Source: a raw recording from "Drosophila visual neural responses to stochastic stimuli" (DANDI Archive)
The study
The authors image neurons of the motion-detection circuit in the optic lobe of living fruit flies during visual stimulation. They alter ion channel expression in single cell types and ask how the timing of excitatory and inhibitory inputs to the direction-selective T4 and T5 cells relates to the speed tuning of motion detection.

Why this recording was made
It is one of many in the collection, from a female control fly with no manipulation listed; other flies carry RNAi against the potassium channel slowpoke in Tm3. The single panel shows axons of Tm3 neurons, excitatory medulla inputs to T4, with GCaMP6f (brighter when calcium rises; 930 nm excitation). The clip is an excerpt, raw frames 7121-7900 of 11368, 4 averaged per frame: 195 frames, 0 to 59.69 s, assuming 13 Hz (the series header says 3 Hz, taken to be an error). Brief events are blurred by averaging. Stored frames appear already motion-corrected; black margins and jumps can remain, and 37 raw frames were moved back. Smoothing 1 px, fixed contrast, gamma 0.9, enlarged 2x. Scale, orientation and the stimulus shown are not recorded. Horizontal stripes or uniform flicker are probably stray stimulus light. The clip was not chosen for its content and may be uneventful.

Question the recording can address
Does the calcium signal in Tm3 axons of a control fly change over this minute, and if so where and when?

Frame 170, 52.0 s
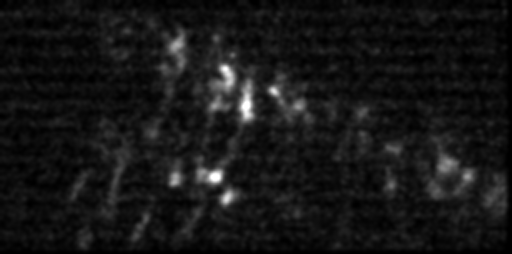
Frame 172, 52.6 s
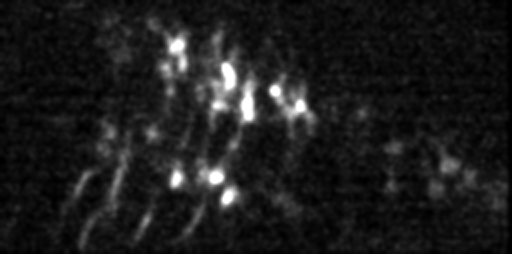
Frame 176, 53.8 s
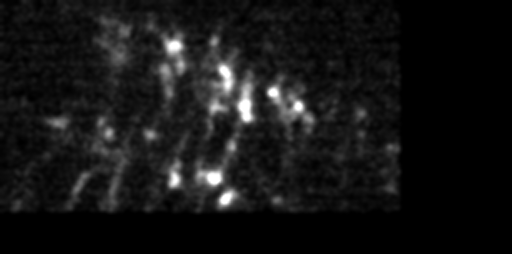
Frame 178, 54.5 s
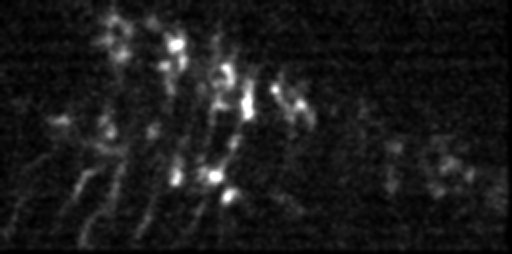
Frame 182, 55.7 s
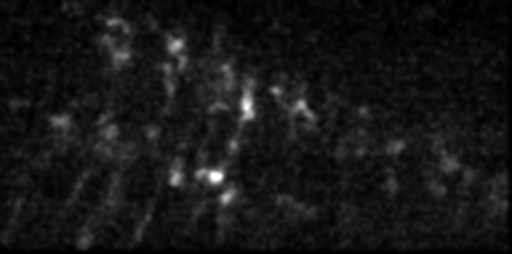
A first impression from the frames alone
The responding group of Tm3 columns switches from the bright half to the dim end after a bout of brain movement. Seen: through the first 42 s the two-lobed terminal and its neighbouring cluster carry every large burst, while the dim-end structures are faint. After the movement at about 43-47.5 s, the next return of stripes leaves the two-lobed terminal almost flat. From about 51.7 s the dim-end terminals, puncta and axons rise several-fold to the display limit and become the largest signal in the clip. The bright-end cluster keeps its outline at 48.6-52.0 s and the dim-end outlines match their earlier faint ones, so pure refocusing is a poor explanation. Inference: the fly's view shifted (retinal or head movement), the stimulus changed position, or a state-dependent gain change favoured these columns. A small tilt of the focal plane that favours the dim end is not excluded. The background does not predict such a switch in a control fly.

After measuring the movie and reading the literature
Active fly visual terminals swap sides once
In one fly, about three seconds after the brain shifted during imaging, a group of visual-neuron endings that had been almost silent became by far the brightest while stray screen light looked unchanged, and the endings that had been active stayed quiet; this happened once and nothing recorded says why.

Missing tests first. Without a stimulus log, an eye or leg camera, a structural marker or the rest of the recording, the cause cannot be tested. What follows is one event in one fly.

Tm3 endings lie in a row that maps visual space. Here the row holds two functional groups. The two-lobed terminal bursts after 5 of 5 early stripe onsets, while the dim end shows only weak activity, tending to the opposite transition. Opposite-phase groups are not unique: control 2632 has them, with a stable preference in 6 of 6 cycles; four other movies respond together along the row. I infer that stripes mark steady grey, because background light varies less with them.

The tissue moved and blurred at frames 140-158. At 158-162, stripes off, much of the dim end and the bright cluster brightened. At the sixth stripe onset the two-lobed terminal did not burst (peak 17, against 55-89). From about frame 168, dim-end terminals, puncta and axons rose 3.5- to 10-fold over their earlier medians. Of 35 left-hand spots, 31 averaged above anything in the 138 pre-movement frames; of 15 right-hand spots, none did. Stripes and stray light matched the earlier stripe epochs.

Several measurements limit this. The failure to burst is clear for the two-lobed terminal but held for only 9 of 15 right spots, and the neighbour cluster still reached 39. Cropping lowers right-end values in frames 173-177, and marks a second displacement inside the burst, after it began. The dim block's sharpness index dropped during the burst to the level of the blurred bout, which favours some focus change, though brightening or clipping could do the same. Against focus as the whole cause, block shifts are 1 px or less, the bright block's sharpness is unchanged, and neighbouring terminals later diverge.

The observation is confirmed, with corrections: the dim end begins to brighten before the stripes return, the main burst starts 1.5-2 s after onset, and 'the bright half stops' is too broad. Averaging and clipping cannot create the rise; the excerpt could hide other such bursts.

A changed view after movement is the likeliest cause (about 0.4), followed by internal state and focus (about 0.2 each). The nearest paper opened shows that retinal movements shift receptive fields and activate visual neurons in Drosophila; only this Tm3 example would be new. None of five other movies repeats it, but only one has similar motion. The source paper could not be opened, and its record does not mention it.

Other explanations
1. Spontaneous or state-dependent activity in these columns, about 0.2. For: no matching light change, long plateau, follows movement. Against: a uniform gain change would not quiet the two-lobed terminal while raising the dim end; hook, extreme and ring fall at the stripe-off transition.

2. Change of focal plane or tilt as the main cause, about 0.2 (raised from 0.12). For: movement before and during the burst; thin axons become clearer; the dim-block sharpness index falls from 0.351 (frames 164-168) to 0.290 (170-174), although a brighter arbor or clipping could also change that index. Against: block shifts of 1 px or less from frame 164; bright-block sharpness unchanged (0.269 to 0.288-0.294); 3.5- to 10-fold rises within about 1 s; neighbours diverge later. One colour and one plane cannot exclude it.

3. A different programmed pattern in this cycle, about 0.12. For: no log, and stray light does not report pattern. Against: same period, stripe amplitude and mean stray light; delayed, staggered onset.

4. Injury, seizure-like or spreading depolarisation, about 0.05. For: staggered spread. Against: most terminals recover within seconds, coinciding with stripe offset.

5. Projection, averaging, excerpting, registration or display artefact, about 0.03. There is no projection (single plane). Averaging 4 raw frames blurs time and, with black lost areas, lowers right-end values in frames 173-177; it cannot create left-end brightening. Excerpting cannot create it but may make it look unique: earlier or later dim-end bursts in the other 10,588 raw frames are unseen. Clipping only truncates peaks.

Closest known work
Nearest, PMC10103069 (opened at matched passages): in Drosophila, retinal muscles shift receptive fields, and spontaneous retinal movements, even tiny ones, activate visual neurons. Same: self-movement can change which part of the scene drives a neuron. Different: electrophysiology of LC14 and HS/VS cells with the retina tracked; no Tm3 and no map along a row of columns. Left as new: one example of activity changing sides along a Tm3 row, with no proof that the retina moved.

PMC9651947 (opened at matched passages): walking and visual rotation suppress some visual projection neurons. Same: behaviour changes visual responses. Different: suppression by cell type, not a shift along one cell type's row.

PMC6823504 (opened at matched passages): two-photon imaging at about 13 Hz of Mi1 with full-field stochastic binary stimuli. Same: similar stimulus and rate. Different: voltage and glutamate in Mi1; no switch in the passages read.

PMC8371135 and PMC5435463 (not opened, search results only): T5 and T4 input physiology and wiring; nothing on this in the abstracts shown.

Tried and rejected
Changed screen light as the trigger: not seen. An apparent drop in right-corner background (10.1 against 12.6-13.1) was mostly cropping; without cropped frames it is 12.0. Pure refocusing: weakened by shifts and neighbour divergence, but the sharpness test partly favours it. Bright end below baseline: not shown. One wave across the whole row: only partly supported; the -0.79 correlation includes right-hand bins with no rise that defaulted to the window start, and pair to extreme rise within about 2 frames. Whole bright half stops responding: too strong, since only 9 of 15 right spots have their weakest onset and the neighbour cluster peaks at 39. Sweeps in 3205 as the same phenomenon: not accepted; direction alternates and they look like moving edges after the flicker ended. Searches for optic-lobe waves, spreading depolarisation and state modulation of Tm3 gave no direct match.

